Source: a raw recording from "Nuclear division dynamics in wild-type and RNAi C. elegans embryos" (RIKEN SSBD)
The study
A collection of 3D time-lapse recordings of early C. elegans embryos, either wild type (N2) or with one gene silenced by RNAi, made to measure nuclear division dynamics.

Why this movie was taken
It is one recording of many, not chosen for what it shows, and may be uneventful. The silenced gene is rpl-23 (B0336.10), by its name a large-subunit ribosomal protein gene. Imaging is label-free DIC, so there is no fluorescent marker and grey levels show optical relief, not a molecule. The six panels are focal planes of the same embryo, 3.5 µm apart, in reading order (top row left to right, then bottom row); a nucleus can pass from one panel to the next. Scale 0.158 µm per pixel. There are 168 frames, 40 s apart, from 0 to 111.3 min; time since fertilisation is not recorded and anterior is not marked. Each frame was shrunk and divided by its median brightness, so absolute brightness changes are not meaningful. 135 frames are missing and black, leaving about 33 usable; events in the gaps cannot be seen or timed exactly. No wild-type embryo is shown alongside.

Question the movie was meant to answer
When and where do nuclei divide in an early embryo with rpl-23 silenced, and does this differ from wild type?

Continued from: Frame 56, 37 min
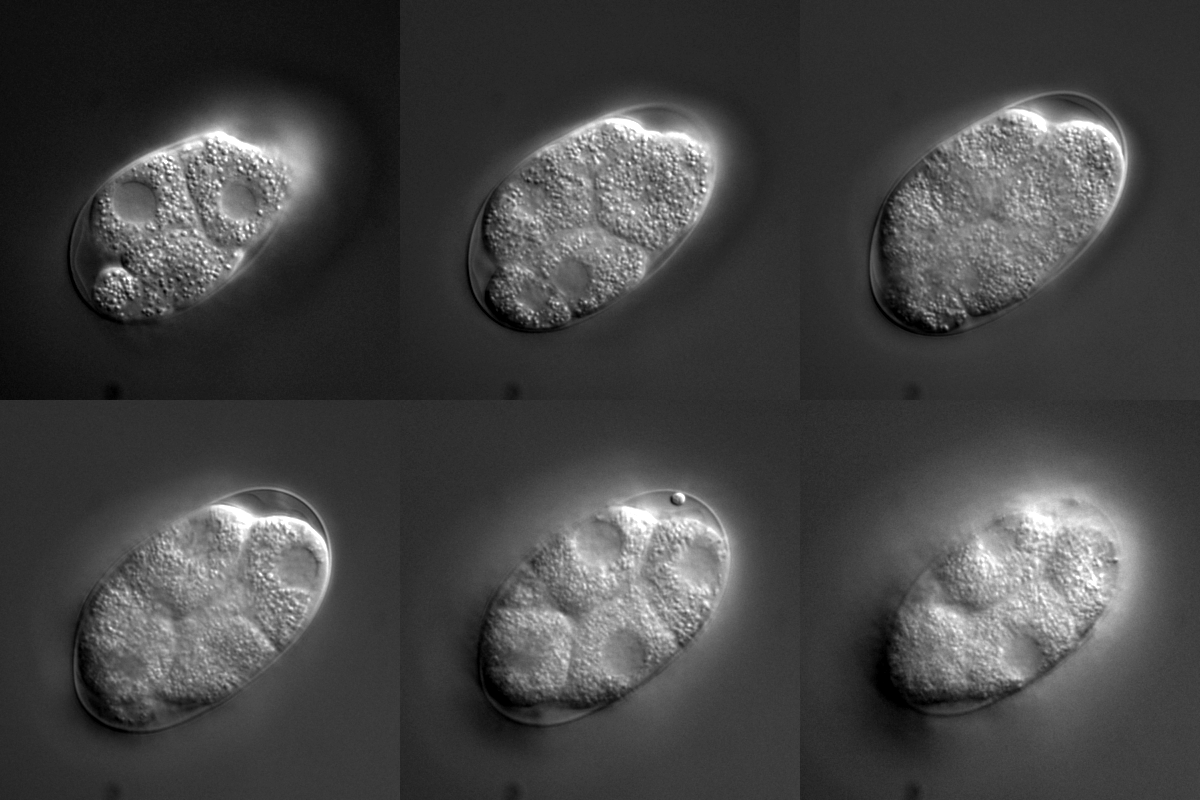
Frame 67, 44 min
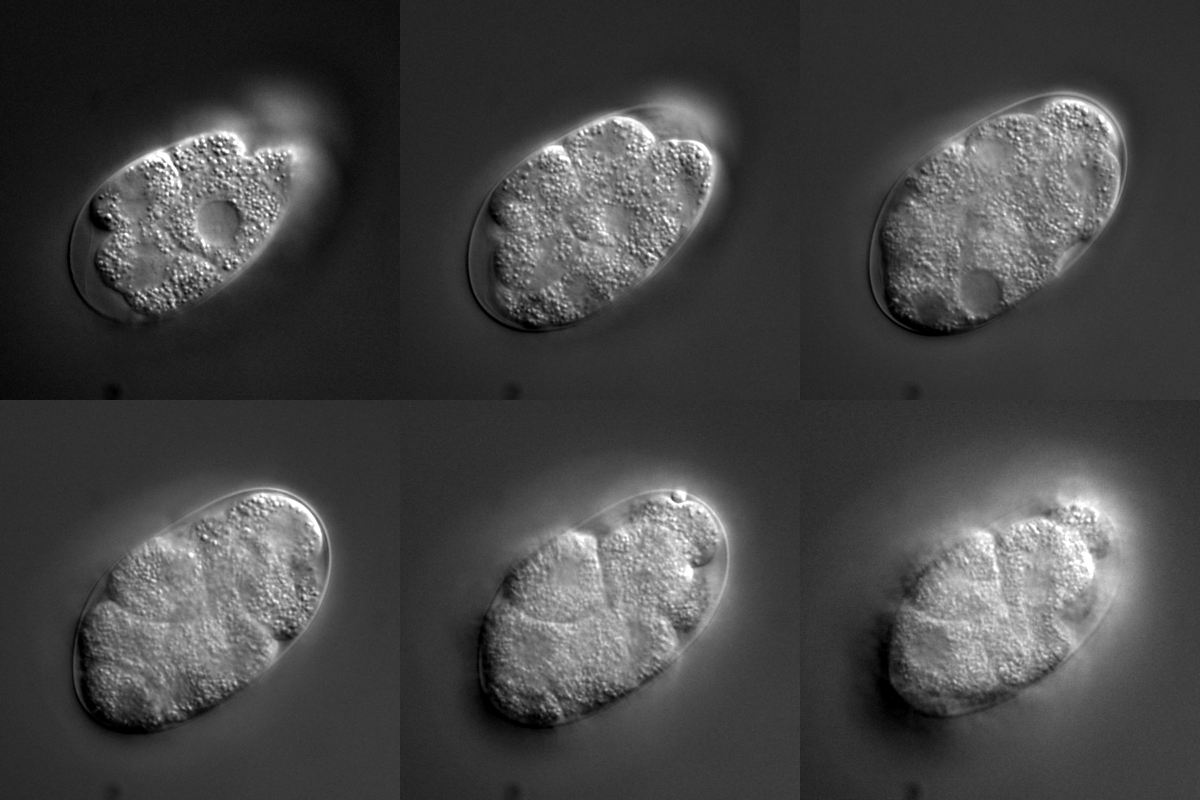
The AB granddaughters have entered their next division round, and at least some have divided, taking the embryo beyond eight cells. The top plane now holds smaller lobed cells separated by new clefts, with a new notch at the posterior edge where the upper posterior AB cell lay. Many clearings are irregular or hazy, suggesting mitosis or telophase, so I cannot confirm all four divisions or an exact count.

Two cells have stayed out of this round. The mid-embryo cell in the top plane keeps a large crisp nucleus where the probable MS nucleus lay at 37 min, and E's nucleus is still crisp, now in the third plane. EMS's daughters therefore still run on a later schedule than the AB cells, as in wild type. P3 has left the top surface and probably sunk beneath neighbours pushed over it by division, and now lies beside E in the third and fourth planes. C's outline has blurred, which could mean mitotic entry or a focus shift.

Cells now fill much of the mid-depth anterior gap, probably driven by mitotic elongation and crowding. rpl-23 RNAi still shows no obvious cleavage arrest.

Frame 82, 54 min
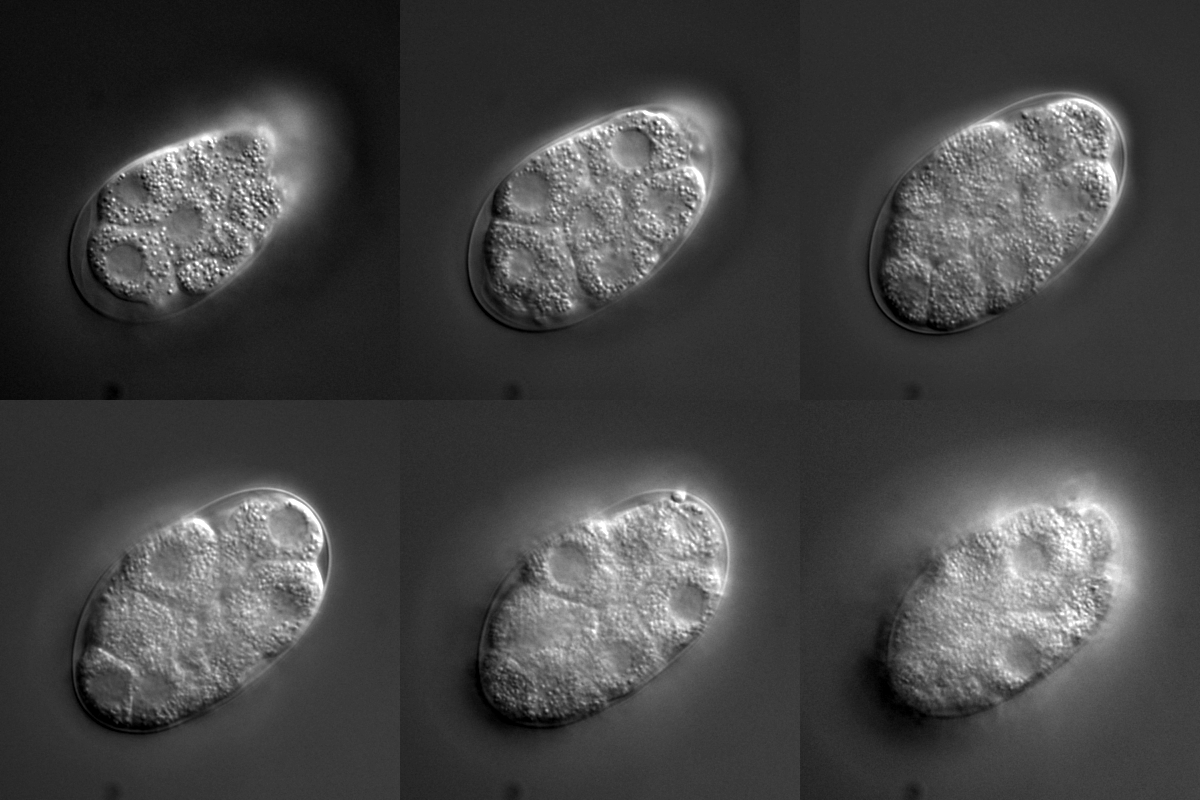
The AB-derived cells have finished their third round of division and returned to interphase, taking the embryo clearly beyond the 8-cell stage. At 45 min their nuclei were only starting to re-form, while the probable MS and E nuclei stayed large and crisp. By 54 min the posterior upper AB cell, notched at 44 min, is two cells split by a sharp membrane, each with a crisp nucleus in the top two planes. Further crisp nuclei fill the anterior cells through the second to fifth planes. The clefts have mostly closed, as expected when mitotic rounding relaxes and cells adhere again.

MS and E have probably divided next. Several smaller nuclei in the top two planes replace MS's single large one. E's nucleus is also gone; near its place a smaller nucleus lies on the flank in the second plane, and a sharp membrane separates two posterior clearings in the fourth. One of those is probably E's posterior daughter, and the other, at the tip, P3. Dividing after the AB round is what these lineages do in wild type, but the daughters cannot be followed one by one across the gap.

The hazy deep central cell may be in mitosis or out of focus. Cleavage continues without obvious arrest.

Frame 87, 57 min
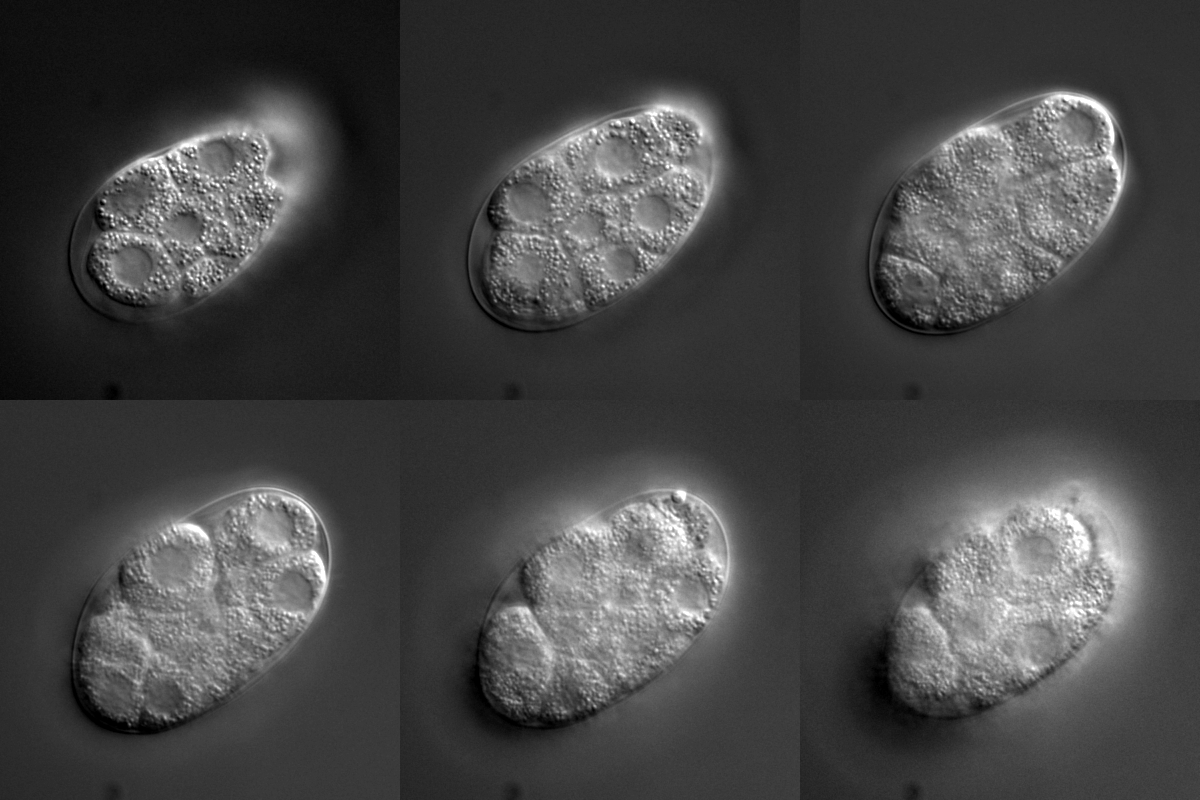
The deep posterior cell, probably C, has completed or nearly completed division. The hazy central cell at 54 min was therefore probably in mitosis rather than just out of focus. By 56 min a sharp new membrane crosses its former territory in the fifth and sixth planes, ending in a notch at the flank, where a furrow would be expected. The posterior daughter has a faint clearing by 57 min, consistent with a nucleus reforming, while the sister's is less defined. C dividing after the AB round fits the wild-type order, though its identity rests on position.

The AB-derived cells have not divided. Their nuclei remain round and several look larger and sharper, as in the sixth plane, probably through continued nuclear import, although cells are also shifting in depth. One flank nucleus has moved from the fifth plane to the fourth. The posterior tip cell, possibly P3, now has a clearer boundary and nucleus in the third plane, as C's division reshapes its surroundings. Cleavage still shows no arrest under rpl-23 RNAi.

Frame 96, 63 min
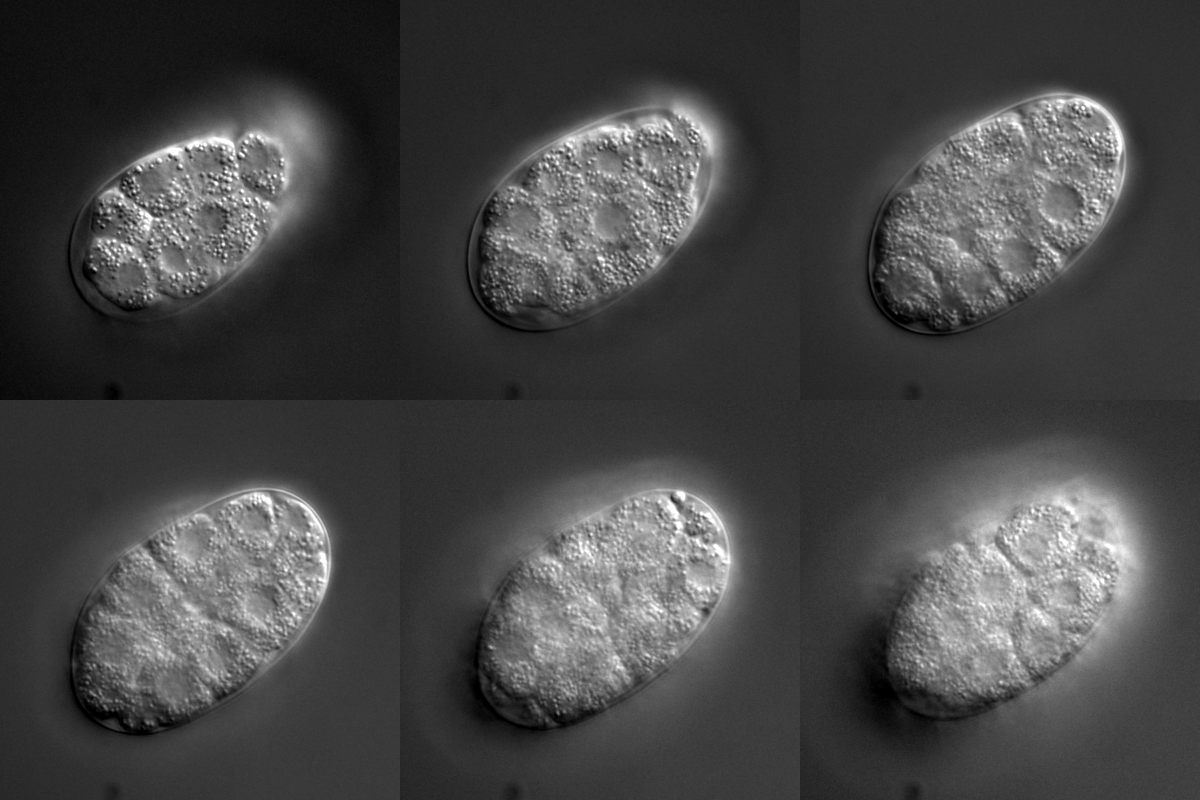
The AB-derived cells have gone through another roughly synchronous division, so the embryo now holds more and smaller cells at its unchanged overall size. In the fourth and sixth planes, sharp membranes now part smaller cells where single anterior cells held large round nuclei, and the big rounded flank cell in the fourth plane is gone. A new lobed cell stands behind a cleft at the anterior edge of the top plane. Many nuclei are small and soft-edged, consistent with recent reassembly. The round at 57 min was therefore late interphase, and its large nuclei fit growth before division.

Two cells on one flank seem to have sat this round out: their round, crisp nuclei lie in the third plane near positions they held in the second. They could be slower MS or E daughters, pushed deeper as neighbours divided. In wild type, E daughters ingress around 26 cells, but this small shift does not establish gastrulation.

Lineage asynchrony probably persists despite rpl-23 RNAi; subtle slowing cannot be judged.

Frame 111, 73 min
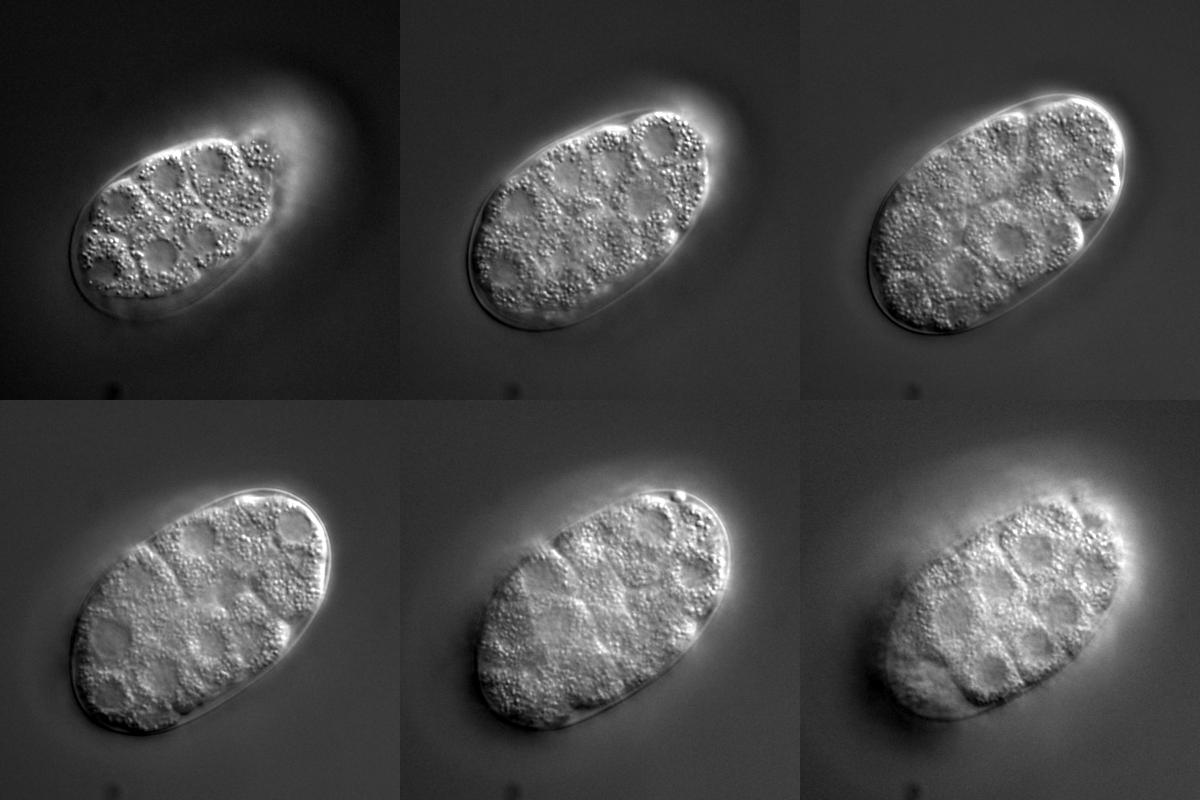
Most AB-derived cells are in interphase after the division seen at 63 min. Their soft nuclei have become round and well outlined, six or so filling a mosaic of closely fitted cells in the top plane and several more sharply edged in the sixth. Nuclear import probably drives this growth, while adhesion and cortical relaxation close the cleft that set off the anterior cell. I see no sign of another AB round, which is unsurprising: in wild type these cycles lengthen as cells get smaller.

The slower flank cells have divided instead. At 69 min two rounded cells with the largest nuclei in the embryo bulge along this flank in the first three planes; by 73 min smaller cells with clearly smaller nuclei stand in their places. They are probably the MS daughters, which in wild type divide after this AB round and before the 26-cell stage. A third flank cell, in the fourth plane at 69 min, has not divided: its large, crisp nucleus now stands out in the third plane. It is probably an E daughter, since wild-type E daughters pause longest, but inward movement is not established yet.

Posteriorly, a boundary and flank notch in the sixth plane set off a pale cell, and two nuclei lie close together in the fourth. C- or P3-lineage division could explain this, as could shifting in depth. Nuclei recover without obvious arrest under rpl-23 RNAi.

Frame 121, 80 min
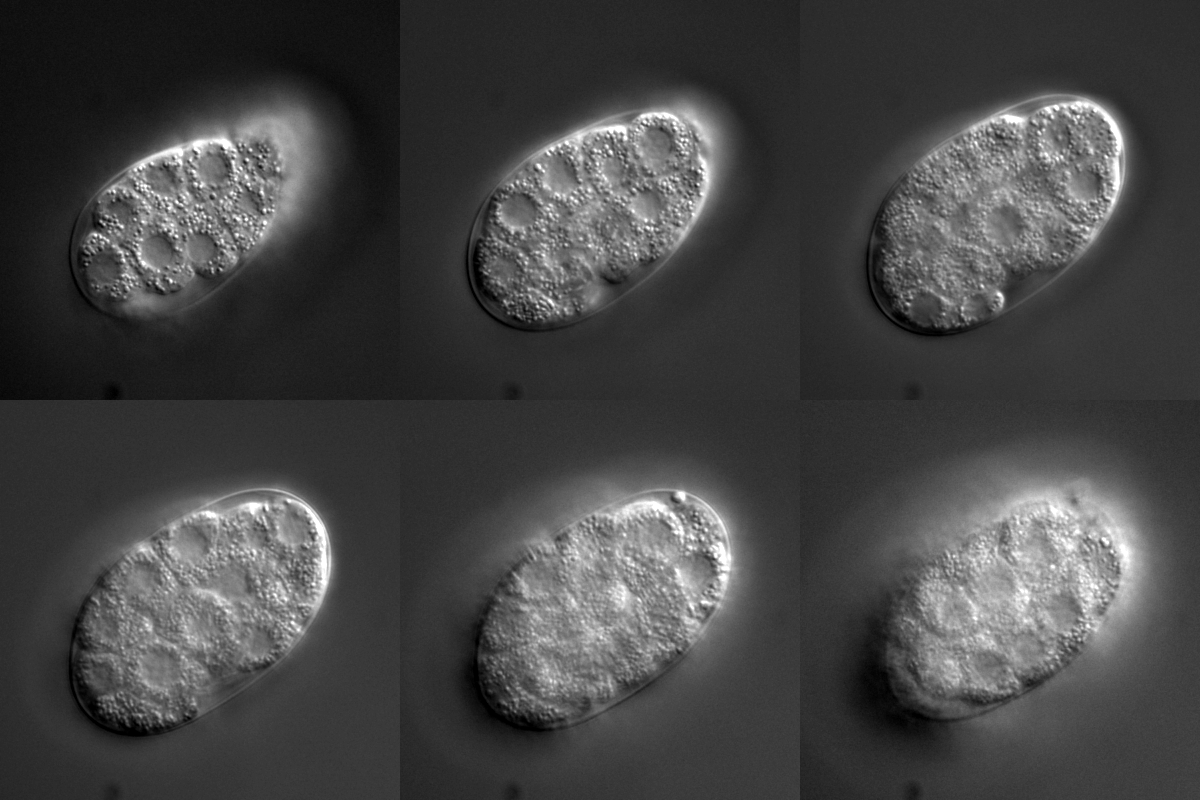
The embryo may be starting gastrulation, carrying cells inward from one flank while most of the others stay in interphase. The flank cell with the large nucleus at 73 min no longer dominates the third plane. A smaller, softer nucleus now lies slightly further inward, and the outer surface there has sunk into a concavity spanning the second to fourth planes. In wild type, E daughters constrict their apices using actomyosin and ingress near the 26-cell stage, so the place and approximate stage fit. Without continuous tracking, division or cell rearrangement could also account for the dip.

Two small posterior cells now flank the concavity, with rounded nuclei in the third plane. Their position suggests P3 or its daughters, but C descendants are also possible.

AB-derived nuclei remain round in the upper planes, several larger than at 73 min, so these cells probably remain in interphase. Blurred membranes in the sixth plane may reflect depth shifts. rpl-23 RNAi has evidently not prevented this reshaping, though successful ingression remains unproven.

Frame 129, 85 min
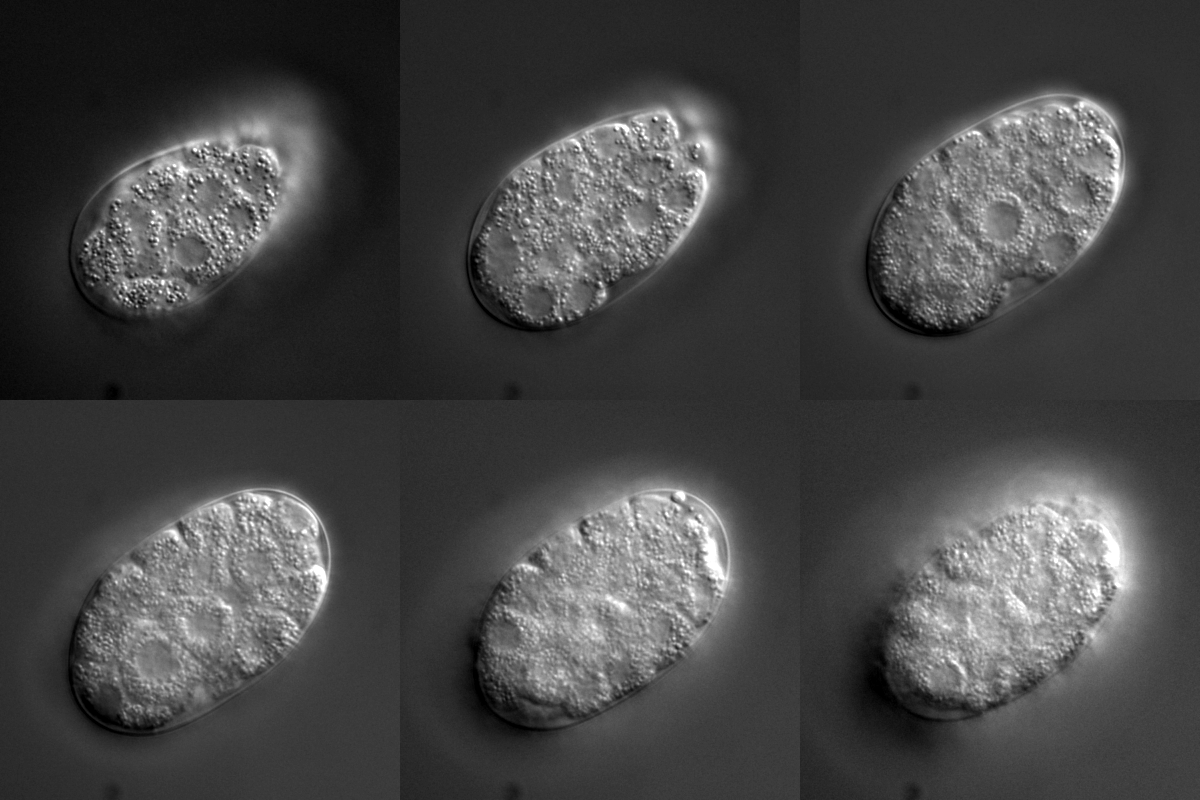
The AB-derived cells have entered another division round, while two deeper cells have kept interphase nuclei, so lineage-specific cycle timing still seems to persist under rpl-23 RNAi. By 83 min one anterior cell in the fourth plane has rounded up and lost its nuclear outline. By 85 min most round nuclei have gone from the upper planes, and deep clefts cut the anterior edge and the far flank, consistent with mitotic rounding and furrowing. I cannot count completed divisions.

The inward-lying nucleus seen at 80 min is now large and crisp across the third and fourth planes, near a second, more posterior one in the fourth. These could be Ea and Ep: in wild type, E daughters gain a gap phase, ingress, and stay undivided while AB divides. The flank dip has narrowed, probably as neighbours close over it. This strengthens the gastrulation reading without proving identity.

The two small posterior cells, possibly P4 and D, keep their nuclei but have shifted up to the second plane.

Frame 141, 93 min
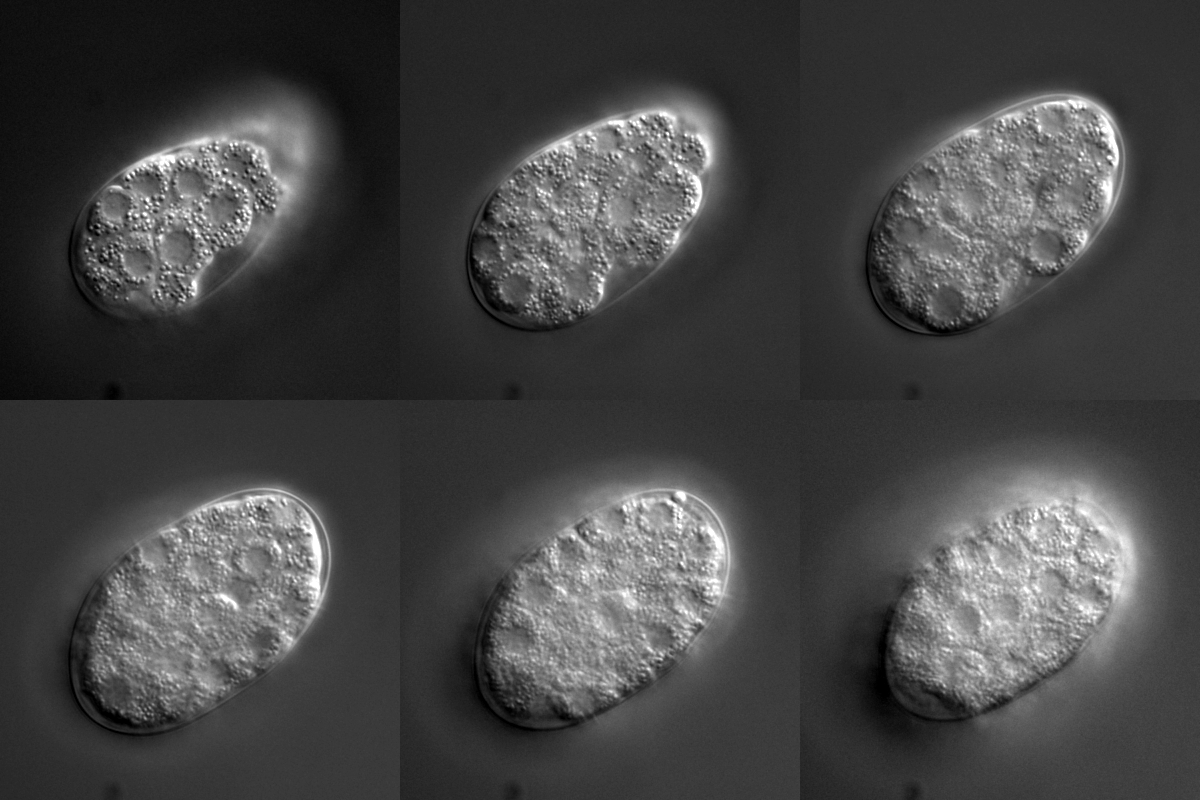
The AB-derived cells have completed or nearly completed the division round suspected at 85 min and returned to interphase. Round nuclei reappear in the top plane by 88 min, while clefts still cut the far flank and anterior edge. By 93 min about six outlined nuclei fill the top plane and those clefts have largely smoothed, as expected when mitotic rounding relaxes and cells adhere again.

The probable E daughters may now be dividing. Their large nuclei remained crisp in the third and fourth planes at 88 min, while neighbours finished mitosis, but both are gone from those places at 93 min. Delayed mitosis fits their wild-type late division after ingression, though neither spindle nor furrow is resolved and movement through depth remains possible.

The flank depression has reopened from the top through the third plane, so its narrowing at 85 min was not lasting closure. Continued gastrulation or cell rounding could reshape it; rpl-23 RNAi still causes no obvious division arrest.

